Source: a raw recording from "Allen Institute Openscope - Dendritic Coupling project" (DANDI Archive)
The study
The project tests predictive-coding ideas by asking whether coupling between apical dendrites and cell bodies of pyramidal neurons depends on how well visual input matches predictions. Mice were habituated to Gabor sequences and natural movies, whose patterns were violated in later sessions.

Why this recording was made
It is one of many sessions, not chosen for what it shows. An awake, head-fixed male mouse (660986, Rbp4-Cre;Camk2a-tTA;Ai93, 84 days) on a wheel views natural movies. Layer 5 pyramidal neurons in the lateromedial visual area express GCaMP6f; brightening reports calcium rises. Two planes were imaged together by two-photon: left, nominal 21 µm, aimed at apical dendrites; right, nominal 379 µm, aimed at cell bodies. Bright cells can ghost at the same spot in the other panel. Stimuli: 'Touch of Evil' reversed 0.8-9.8 s, forward 10.8-19.8 s; 'flower' forward then reversed 20.8-29.8 s, forward 30.8-39.8 s; 'worms' reversed then forward from 40.8 s; 1 s blanks between. Running speed about 0-1 cm/s. The 160 frames cover 0-42.55 s, each averaging three raw frames (11.2 Hz), so faster changes are blurred. Motion-corrected and denoised; contrast fixed per panel, gamma 0.7. Scale not recorded; orientation may be rotated or mirrored.

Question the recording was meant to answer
Does calcium activity in each plane change over time, where, and does it relate to movie onsets, playback direction or the other plane?

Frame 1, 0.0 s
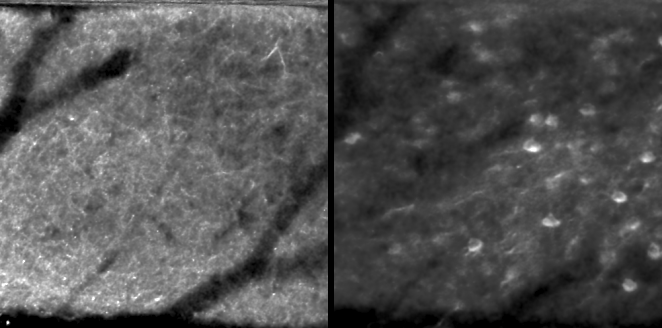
Layer 5 pyramidal neurons span the cortex: basal dendrites and the cell body gather mostly local and feedforward input at depth, while an apical dendrite climbs to layer 1 and branches into a tuft that receives much of the feedback from higher areas. Work elsewhere shows that back-propagating spikes and tuft calcium spikes can link the two compartments. The experiment asks whether that link changes when movies agree with or violate what the mouse has learned to expect. GCaMP6f reports calcium, so somatic brightening would mostly follow spiking, and brightening of a tuft branch would report local or back-propagated dendritic events.

At this moment the screen is blank, just before reversed 'Touch of Evil'. The superficial plane holds a dense felt of fine processes, with one forked branch standing out, interrupted by unlabelled blood vessels. In the deep plane, scattered somata appear as rings or crescents because the indicator fills cytoplasm and is largely kept out of the nucleus. Slender dendrites run obliquely between them, probably because the plane cuts the cells' axis at a slant. A few somata are much brighter, but one frame cannot separate recent firing from high indicator expression, nor show which tuft belongs to which soma.

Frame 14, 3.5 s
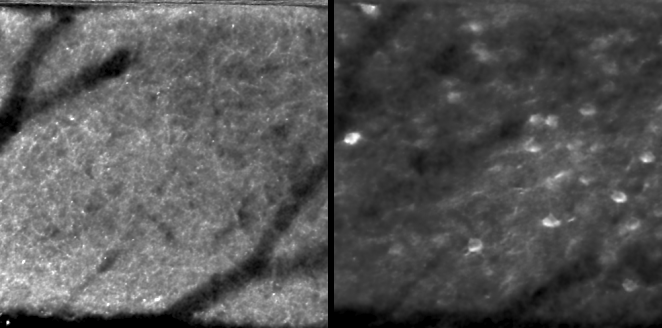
Layer 5 neurons are firing sparsely and mostly one at a time, with no broad response to the start of reversed 'Touch of Evil' at 0.8 s. In the deep plane, calcium surges through one dendrite segment by 0.5 s, still in the blank, and is nearly gone by 1.6 s, about as fast as GCaMP6f reports a brief burst. Its toothed edge probably marks spines. Because the dendrite leaves the plane, a local spike and a back-propagating burst look alike.

A short process beside a soma flashes at 1.3 to 1.6 s while that soma rises only slightly. Somatic starts are scattered: a faint cell peaks at 1.1 s, another flares from 2.4 to 2.7 s, and a third jumps by 2.9 s and stays bright at 3.5 s, suggesting repeated spiking, as a fourth that flickered at 2.1 s joins it. This spread of about two seconds suits movie content or spontaneous activity better than one shared onset response.

Several somata and the forked tuft branch fade, so their initial brightness was largely recent calcium. Other somata hold steady, probably through higher baseline fluorescence. Nothing yet pairs tuft with soma.

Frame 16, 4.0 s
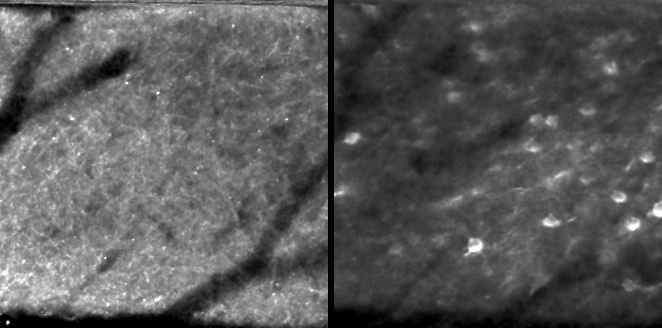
Several layer 5 neurons now fire within about half a second of one another, while diffuse calcium climbs across both planes. One soma jumps by 3.7 s and stays bright. By 4.0 s a neighbour at the edge of the field lights up strongly, a third soma brightens along with its short process, and a distant one emerges from near background. Such quick rises suggest bursts of spikes, while other somata barely change, so only a small subset stands out.

Meanwhile two previously bright somata near the opposite edge dim, as GCaMP6f would if their firing stopped or slowed. The active set is turning over, not simply growing.

An oblique dendrite between the somata also fills by 4.0 s, perhaps carrying back-propagated spikes, though it cannot be traced to a firing cell. In the tuft plane the fine felt of processes brightens in step with the deep plane; a short length flashes at 3.7 s and a thin straight branch emerges by 4.0 s, but no whole tuft lights up. In mouse V1, diffuse neuropil signals pool the activity of many axons and dendrites (PMC5519560), so the wider network is probably more active. Three seconds into the reversed movie, scene content or internal state could drive this.

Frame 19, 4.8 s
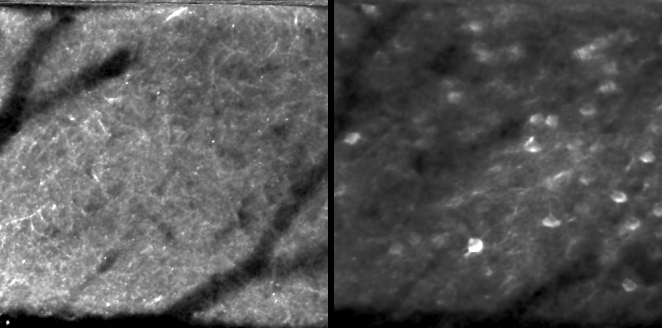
Tuft branches in several places now take up calcium in quick succession, as the diffuse rise in both planes peaks near 4.3 s. A thin straight branch and short lengths beyond a vessel are brightest at 4.3 s. A thick segment near one border fills by 4.5 s and persists, and at 4.8 s a branched dendrite at another edge and a cluster of short segments below a vessel light up. Whole lengths rising together suggest dendritic spikes or back-propagated bursts rather than input to single spines. They have no bright counterpart at the same spots in the soma plane, so ghosting is unlikely.

Among the somata, turnover continues. The brightest cell intensifies by 4.3 s and stays high, while the strong edge cell and its neighbour fade by 4.5 s, probably as firing stops. By 4.8 s two or three others rise, one with a bright process at its body, perhaps its apical trunk base.

The timing allows tuft–soma coupling, but no branch can be traced to a soma. Four seconds into the reversed movie, scene content or a spontaneous change in network state could explain it.

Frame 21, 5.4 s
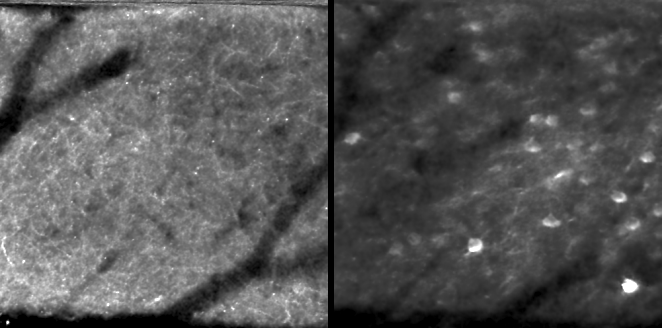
The tuft event proves brief, while a new soma starts a strong burst, so the two planes briefly diverge. By 5.1 s the branched edge dendrite, the cluster below the vessel and the thick border segment have all lost at least half of their calcium rise, and by 5.4 s they are close to baseline. Such quick decay suggests one short dendritic event in each rather than sustained drive. Another short branch at the same edge lights up at 5.1 s and stays bright at 5.4 s, without a bright counterpart in the soma plane.

Among the somata, a dim cell beside a deep vessel brightens sharply by 5.1 s and reaches the display limit by 5.4 s, probably by firing repeated spikes. The cell with the bright process dims along with that process, as expected if they belong to one neuron, and the previously brightest soma declines slightly. A nearby dendrite segment brightens late.

The new branch and soma overlap in time, but anatomy still does not pair them. No stimulus transition occurs here, so scene content or spontaneous firing remain possible.

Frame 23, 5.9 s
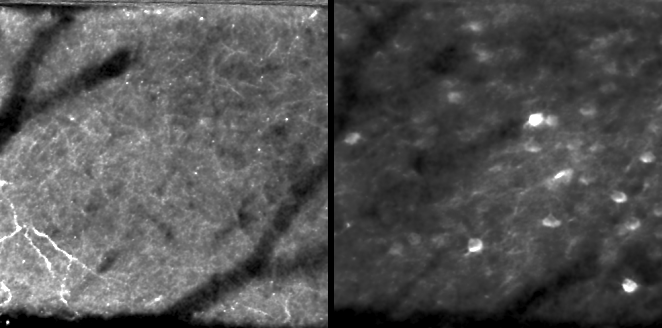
A large part of one apical tuft takes up calcium almost at once, the clearest dendritic event so far. By 5.9 s a forked dendrite at the edge of the superficial plane glows along its trunk-like segment and several daughter branches, all inconspicuous at 5.6 s. Such rapid, tree-wide filling suggests a regenerative tuft calcium spike or a back-propagated burst rather than scattered synaptic input. The short branch from 5.4 s had already faded by 5.6 s, so it was probably a separate event. Branches beyond the deep vessel peak at 5.6 s and then weaken.

In the soma plane, one cell of a close pair jumps to the display limit between 5.6 and 5.9 s while its partner barely changes, so firing is cell-specific. An elongated soma or dendrite flashes at 5.6 s and partly fades, and the vessel-side cell dims. A faint new speck matching the tuft's fork is probably a ghost. The tuft and the paired soma coincide, but continuity is unseen, and no movie transition occurs.

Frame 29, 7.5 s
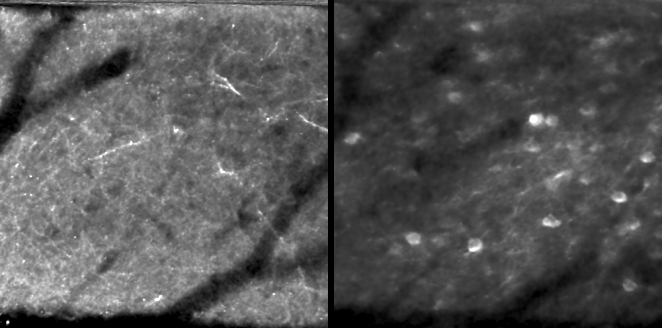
The large tuft event ends and, after a quiet gap, a second, more scattered tuft event begins. Calcium stays high throughout the forked dendrite at 6.2 s, falls steeply in all its branches by 6.4 s and leaves only a faint trace by 6.7 s. This shared decline supports one brief event across the tree. Thin branches should clear calcium faster than somata, so the paired soma's slower fade, still bright at 7.5 s, neither confirms nor excludes a link.

Few new tuft branches light up until 7.5 s, when at least four separated segments and several puncta brighten within about 0.3 s. They could be pieces of one or two tufts dipping through the thin plane, or several neurons recruited together. A previously dim soma also brightens at 7.5 s, probably with a spike burst, while the vessel-side cell has faded. That soma is a candidate partner, but coincidence alone cannot assign it. No movie transition occurs, so scene content or internal state remains possible.

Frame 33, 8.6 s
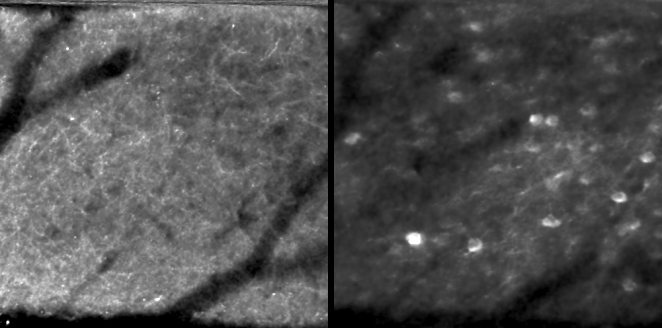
The scattered tuft event resolves into one brief, synchronous calcium transient. The separated branches all strengthen to 7.8 s, when a thin dendrite crossing the deep vessel and segments beyond it also fill. All drop sharply by 8.0 s and are near baseline by 8.6 s. This shared time course favours a regenerative or back-propagated event across one wide tuft sampled in pieces, over independent synaptic inputs, although synchronous tufts of several neurons would look the same.

In the soma plane, one cell goes from moderate to the display limit between 7.5 and 7.8 s, probably with a strong spike burst. It stays there through 8.6 s, outlasting the tuft. Continued firing or slower calcium clearance from the larger soma could explain this, and saturation hides any early decay. A second, fainter soma flashes at 7.8 s and fades quickly, so timing alone offers two candidate partners. The formerly bright paired soma and another cell dim, and the reversed movie continues without a transition.

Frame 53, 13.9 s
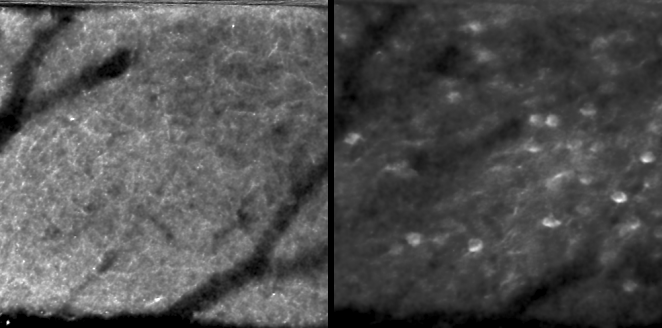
Layer 5 somata keep firing in brief, cell-specific bursts across the blank and into forward 'Touch of Evil', while tuft events become small. The soma saturated at 8.6 s loses more than half of its calcium by 9.4 s, before the reversed movie ends, and is a dim ring by 10.4 s, in the blank. Its burst had therefore probably stopped before the screen cleared. It rises again, more modestly, from 12.6 to 13.4 s, suggesting fewer spikes.

About 0.4 s after forward onset, at 11.2 s, one cell of the close pair reaches the display limit while its neighbour stays moderate; it falls back by 12.0 s. This is the partner that stayed quiet at 5.9 s, so the two can fire independently. Diffuse calcium in both planes also climbs after onset and peaks near 11.8 s, about 1 s in, as a weak network response to the new movie would.

The tuft plane is not silent: short branches glow faintly at 11.8 s, and a small branched dendrite near the border fills at 13.4 s and fades by 13.6 s. An elongated soma near the pair peaks at that same moment, a candidate partner but unconnected in view. A diffuse cell or process at the deep vessel's end brightens by 13.9 s.

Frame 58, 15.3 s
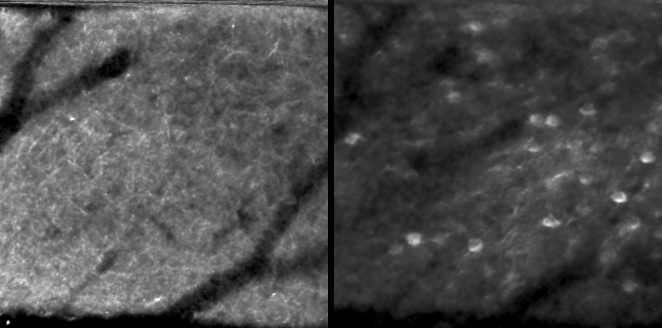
The neuron that burst near 8 s fires strongly again about 3.7 s into forward 'Touch of Evil', yet no broad calcium event follows in the tuft plane. Its soma goes from moderate, still settling after its smaller rise at 13 s, to near the display limit between 14.2 and 14.5 s, stays there at 14.7 s and is well down by 15.3 s. This fast rise and slower decline fits a short spike burst, with GCaMP6f and calcium clearance shaping the tail. A dim cell just beside it barely changes, so the drive is again cell-specific.

The diffuse structure at the deep vessel's end peaks at 14.2 s and drops by 14.5 s, as the soma rises, so the two are sequential rather than synchronous.

The scattered tuft segments that lit with this soma's first burst, at 7.5 to 7.8 s, stay dark now, which weakens their pairing. Absence alone does not settle it: in mouse V1 about 40% of somatic calcium events fade before reaching the distal tuft (PMC6974354), and this neuron's tuft may lie outside the plane. Because the cell is active in both playback directions, it shows no exclusive direction preference.

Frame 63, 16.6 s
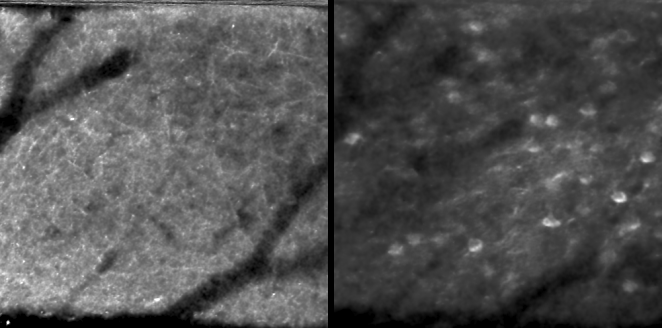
The burst of the neuron that fired at about 14.5 s is now over, and its dim neighbour begins to activate only after it has recovered. The first soma keeps losing calcium through 15.8 s and is close to its dim resting level by 16.1 s. This smooth decline without a second rise fits calcium extrusion and GCaMP6f unbinding after firing stops. The adjacent cell stays dim until 16.3 s, then brightens modestly by 16.6 s, probably with a few spikes. The two cells fire about two seconds apart, so adjacency does not make them burst together, though they could still prefer different moments of the movie.

Farther away, near the close pair, a previously inconspicuous soma brightens by 16.1 s and largely fades by 16.6 s, suggesting a shorter burst. The tuft plane shows no broad calcium event alongside either cell. With forward 'Touch of Evil' running uninterrupted, neither rise marks an onset response.

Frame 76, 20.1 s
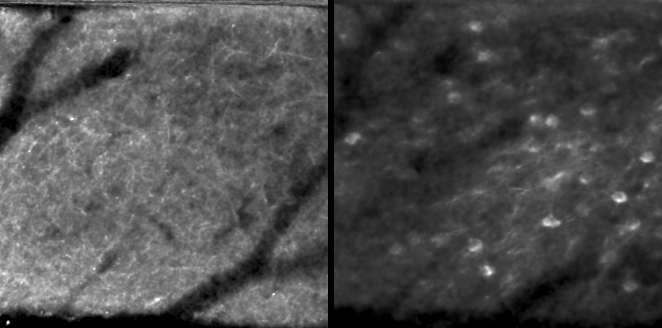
The tuft plane becomes strongly active again late in forward 'Touch of Evil'. At 16.9 to 17.1 s one short tuft branch fills brightly and a few fainter lengths join it, all nearly clear by 17.7 s, while two distant somata flare, probably with separate spike bursts; a faint matching streak in the soma plane is probably a ghost. Another soma beside the deep vessel rises at 17.7 s and fades by 19.0 s.

A larger sequence then crosses both planes. From 18.7 s many thin tuft lengths fill near the field's lower vessel, and an oblique dendrite at soma depth, the same one that lit at 4.0 s, fills by 19.0 s. At 19.3 s long, separated tuft branches light up across the field; they weaken by 19.5 s and are nearly clear by 19.8 s. One of the 17.1 s somata starts to rise as they peak but is brightest only at 19.8 s and stays bright at 20.1 s. The tuft event ends as the screen blanks, so offset did not trigger it. The soma lags the tuft by about half a second, which fits continued spiking after a shared event or recruitment of another neuron; no continuous dendrite links them.

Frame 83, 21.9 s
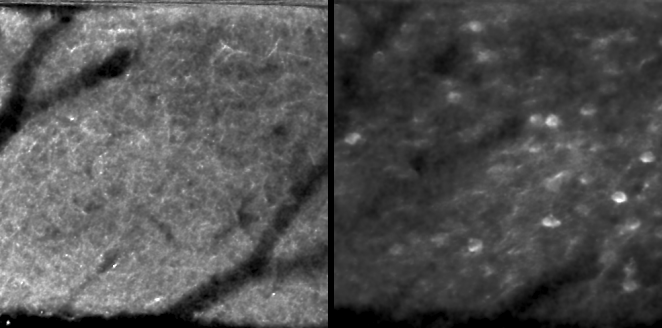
After a lull through the blank, layer 5 activity returns in both planes over the first second or so of forward 'flower'. The soma still bright at 20.1 s loses most of its calcium by 20.6 s and is nearly inconspicuous by 21.4 s, so its burst probably ended before the movie began at 20.8 s.

Diffuse calcium, at its lowest in the blank, climbs in both planes from about 0.3 s after onset and is still high at 21.9 s. Neuropil in mouse V1 responds to visual stimuli more reliably than single somata (PMC5519560), so this is probably a weak, distributed response to the movie, slowed by GCaMP6f.

Against it, individual events stand out by 21.9 s, 1.1 s into the movie. The member of the close pair that fired at 11.2 s brightens while its partner stays moderate, and a small, irregular body or process lights up beside a deep vessel. An already bright soma rises more gradually from about 21.4 s. In the tuft plane a short forked branch, segments between the superficial vessels and a distant punctum brighten, probably through dendritic spikes, back-propagated bursts or local input. Tuft and soma remain unpaired.

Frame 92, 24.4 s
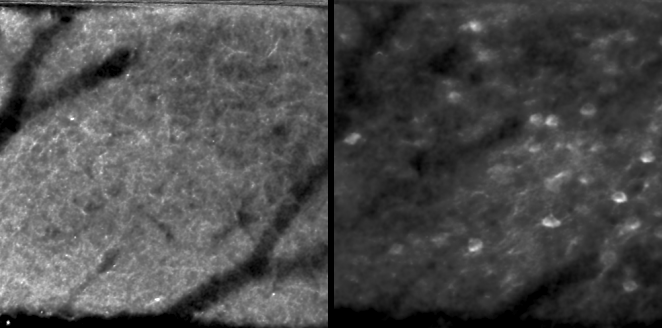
The network turns over through brief, staggered events rather than sustaining the activity seen at 21.9 s. The active member of the close pair peaks at 22.2 s and then loses calcium, suggesting that its firing slowed or stopped, while the small body beside the deep vessel fades and rises again at 23.0 s. A previously inconspicuous soma brightens from 22.2 s, is brightest at 22.5 s and is nearly gone by 23.0 s, as expected after a short spike burst.

The tuft plane activates later and separately. A long thin branch fills at 23.0 to 23.3 s and weakens by 23.5 s, when several scattered short segments and puncta brighten, clearing by 24.1 s. At 23.5 s dendrites in the soma plane also flash, one along the deep vessel's edge next to the small body, without bright counterparts at the same spots in the tuft plane, so ghosting is unlikely. Another soma rises by 23.5 s, peaks at 23.8 s and is fading by 24.4 s.

This overlap permits coupling between compartments but identifies no tuft–soma pair. The movie continues without a screen transition, so scene content or spontaneous activity could drive these events.

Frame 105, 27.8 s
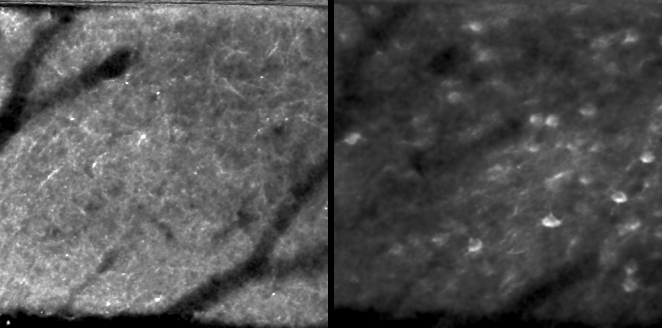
The scattered tuft pattern of 7.5 to 7.8 s fires again, almost branch for branch, in a different movie. First, a layer 5 cell with a short process on its upper side, perhaps the base of its apical trunk, jumps by 26.2 s, reaches the display limit at 26.5 s and is falling by 27.0 s, as after a spike burst, while the tuft plane stays quiet. Then at 27.0 to 27.3 s a forked segment, a V-shaped branch, a long straight length and the thin dendrite across the vessel fill together, and most have cleared by 27.8 s.

Such a repeat strongly favours one neuron's tuft, or a fixed group of neurons, over chance co-activity; in V1, branches of one layer 5 tuft nearly always rise together (PMC6974354). Neither soma that lit with the pattern at 7.8 s rises now, so neither is likely to be its owner. The 26.5 s soma is a poor match too, since it is already declining. Because nearly all tuft events elsewhere accompany somatic ones (PMC6974354), the owner probably lies outside the imaged soma plane.

At 27.8 s a different set of short branches, puncta and a few somata brightens. If 'flower' reverses midway, near 25.3 s, the tuft event lags by about two seconds, so no clear link to direction emerges.

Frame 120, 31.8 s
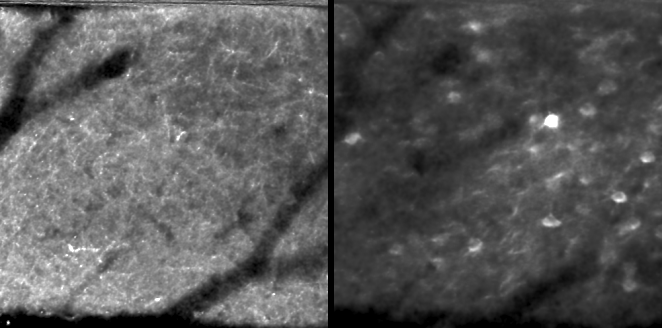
A second tuft group peaks near the end of 'flower', activity subsides, and both planes strengthen about 1 s into the forward replay. The branches emerging at 27.8 s peak at 28.1 s, when three somata flare together, and most clear by 28.4 s; another soma peaks at 28.6 s. Late in the blank, at 30.5 s, one member of the close pair, a distant soma and a dendrite segment brighten briefly and diffuse calcium rises in both planes, falling again as the replay begins. Neurons can therefore fire without a movie, although delayed offset responses remain possible.

By 31.8 s the same pair member reaches the display limit, probably through a strong spike burst, while its partner stays moderate. A jagged tuft branch, a mid-field cluster and a spot near one edge also fill, without bright counterparts in the soma plane.

The somatic pattern repeats the first forward 'flower': this pair member, the soma that peaked at 22.5 s and the small body beside the deep vessel all rose 1.1 to 1.7 s into that presentation, and all are rising 0.8 to 1.1 s into this one. That supports shared scene content or a 'flower' onset response over chance. The tuft pattern differs, and two presentations cannot establish tuning.

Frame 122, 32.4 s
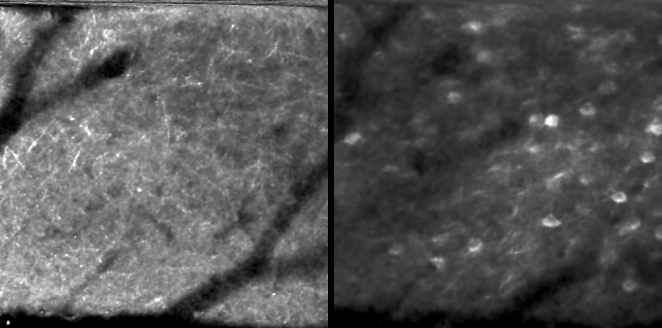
A new group of tuft branches takes up calcium just as the previous group clears, so the active dendrites switch within about half a second. The jagged branch and mid-field cluster lose most of their signal by 32.1 s, when a few puncta and short lengths beside the superficial vessel begin to brighten. By 32.4 s a V-shaped branch, several separated straight segments and processes across that vessel have filled. Whole lengths rising together again favour a dendritic or back-propagated event, in one tuft cut into pieces or in several.

In the soma plane, a cell near one edge emerges from near background between 32.1 and 32.4 s, in step with this second tuft event, and is its best candidate partner. The smaller soma that repeats from the first 'flower' is also at its brightest at 32.4 s, but it has been raised since 31.6 s, so it fits less closely. The saturated pair member is declining while its neighbour stays moderate, making the pair member a weaker candidate still. Diffuse calcium is still raised in both planes about 1.6 s after onset. Forward 'flower' continues without a transition, so scene content or spontaneous recruitment remains possible.

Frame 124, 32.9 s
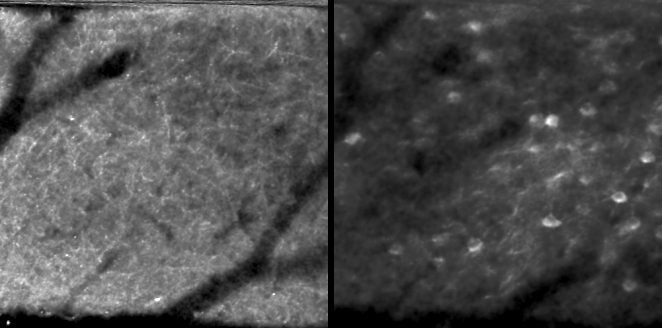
The second tuft event ends as one brief calcium transient, and only one of the two candidate somata follows it down closely. The V-shaped branch, the straight segments and the processes across the superficial vessel all weaken by 32.6 s and are almost back to baseline by 32.9 s. Their shared fall over about half a second again fits a single short regenerative or back-propagated event, in one tuft or several synchronised ones, rather than sustained synaptic drive. One punctum beside the vessel stays bright, probably from high resting fluorescence.

In the soma plane, the edge cell drops by 32.6 s and is back to background by 32.9 s, suggesting a short burst. The smaller soma is still near its peak at 32.6 s and remains raised at 32.9 s. Somata usually clear calcium more slowly than dendrites (PMC6974354), so its lag does not exclude it, but the matching rise and fall make the edge cell the stronger candidate. The bright pair member fades slowly and its neighbour stays moderate. Another small soma faintly emerges by 32.9 s without a broad tuft event, as forward 'flower' continues.

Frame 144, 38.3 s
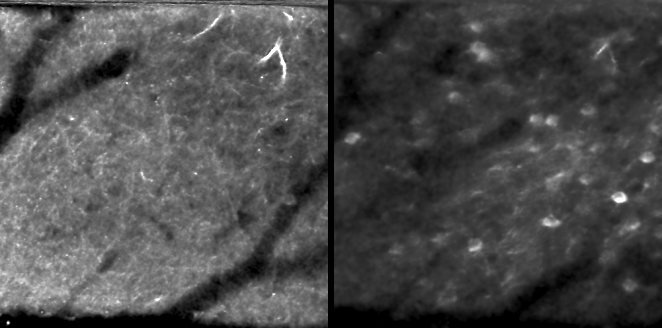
The two planes alternate more than they match through the second half of forward 'flower'. An already bright soma bursts to the display limit at 34.0 s while the tuft plane is quiet. Three tuft groups then fire in sequence: a long branch near the superficial vessel's blunt end with an oblique fork at 34.5 s, a segment near the border at 34.8 to 35.1 s, and branches between the vessels with a border arc at 35.3 s. Each lasts about half a second, so separate neurons or tufts probably take turns. The long branch and border segment had each been active before, at 23.3 and 19.3 s. One dim soma peaks at 35.1 s with the border segment, a candidate partner.

Two neighbouring somata follow in turn, one reaching the display limit at 36.4 s and the other at 37.2 to 37.5 s, while few tuft branches are active. Each has fired without the other before, so they are separate neurons. The 34.0 s soma also bursts again at 36.7 s.

From 37.7 s a forked tuft dendrite fills along both arms with other segments near the border, and it is still bright at 38.3 s, probably a regenerative or back-propagated event. It is the fork that glowed at 0 s, and the faint matching fork among the somata is likely its ghost. No screen transition occurs.

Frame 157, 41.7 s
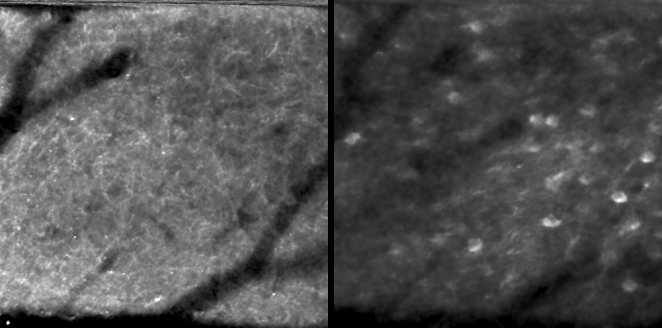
The forked tuft dendrite clears its calcium, and both planes settle into a lull through the end of forward 'flower' and the blank, before diffuse calcium rises with reversed 'worms'. Both arms weaken by 38.8 s and are near baseline by 39.3 s, with the border segments fading alongside, again fitting one brief regenerative or back-propagated event. A short stretch of one arm stays faintly visible through 41.7 s, probably resting fluorescence. The matching fork among the somata fades in step, supporting the ghost reading.

Among the somata, the broad, irregular pair of cells keeps dimming and the brightest one declines slowly, as expected if firing has slowed or stopped. Other somata hold steady.

No broad tuft event or strong new soma appears at 41.2 or 41.7 s, 0.4 and 0.9 s after 'worms' onset; a few tuft puncta brighten. Yet the fine processes of both planes brighten together from their low in the blank, starting within about 0.4 s of onset and still climbing at 41.7 s, as they did after forward 'Touch of Evil' and the first 'flower' onset. A new movie thus probably evokes a weak response spread over many axons and dendrites without recruiting any single imaged neuron strongly at first.

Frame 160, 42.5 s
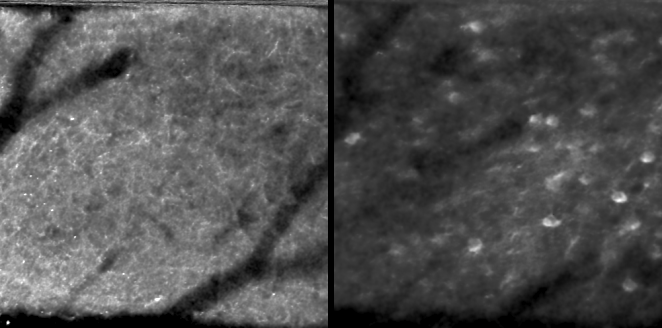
One layer 5 neuron breaks the lull with a short burst about 1.2 s into reversed 'worms', just as diffuse calcium peaks, while the tuft plane stays without a broad event. Its soma, at the field's edge beside a deep vessel, emerges from near background as a ring by 42.0 s, is still bright at 42.3 s and has mostly faded by 42.5 s. This brief rise and fall suggests only a few spikes. A distant soma and the short process at its side also brighten modestly by 42.0 to 42.3 s and then ease, perhaps with weaker firing, while the close pair and the brightest somata hold steady.

In the tuft plane, the fine background is brightest near 42.0 s and only a few scattered puncta stand out, possibly spines or boutons receiving local input. The firing cells' tufts may lie outside this thin plane, so uncoupling is not shown. The burst falls about when the diffuse signal peaked after earlier onsets, so a slow response to the new movie is plausible, though scene content and spontaneous firing remain possible. None of the three cells that repeated during forward 'flower' joins in, and with 'worms' just begun, the recording offers no repeat to test this.

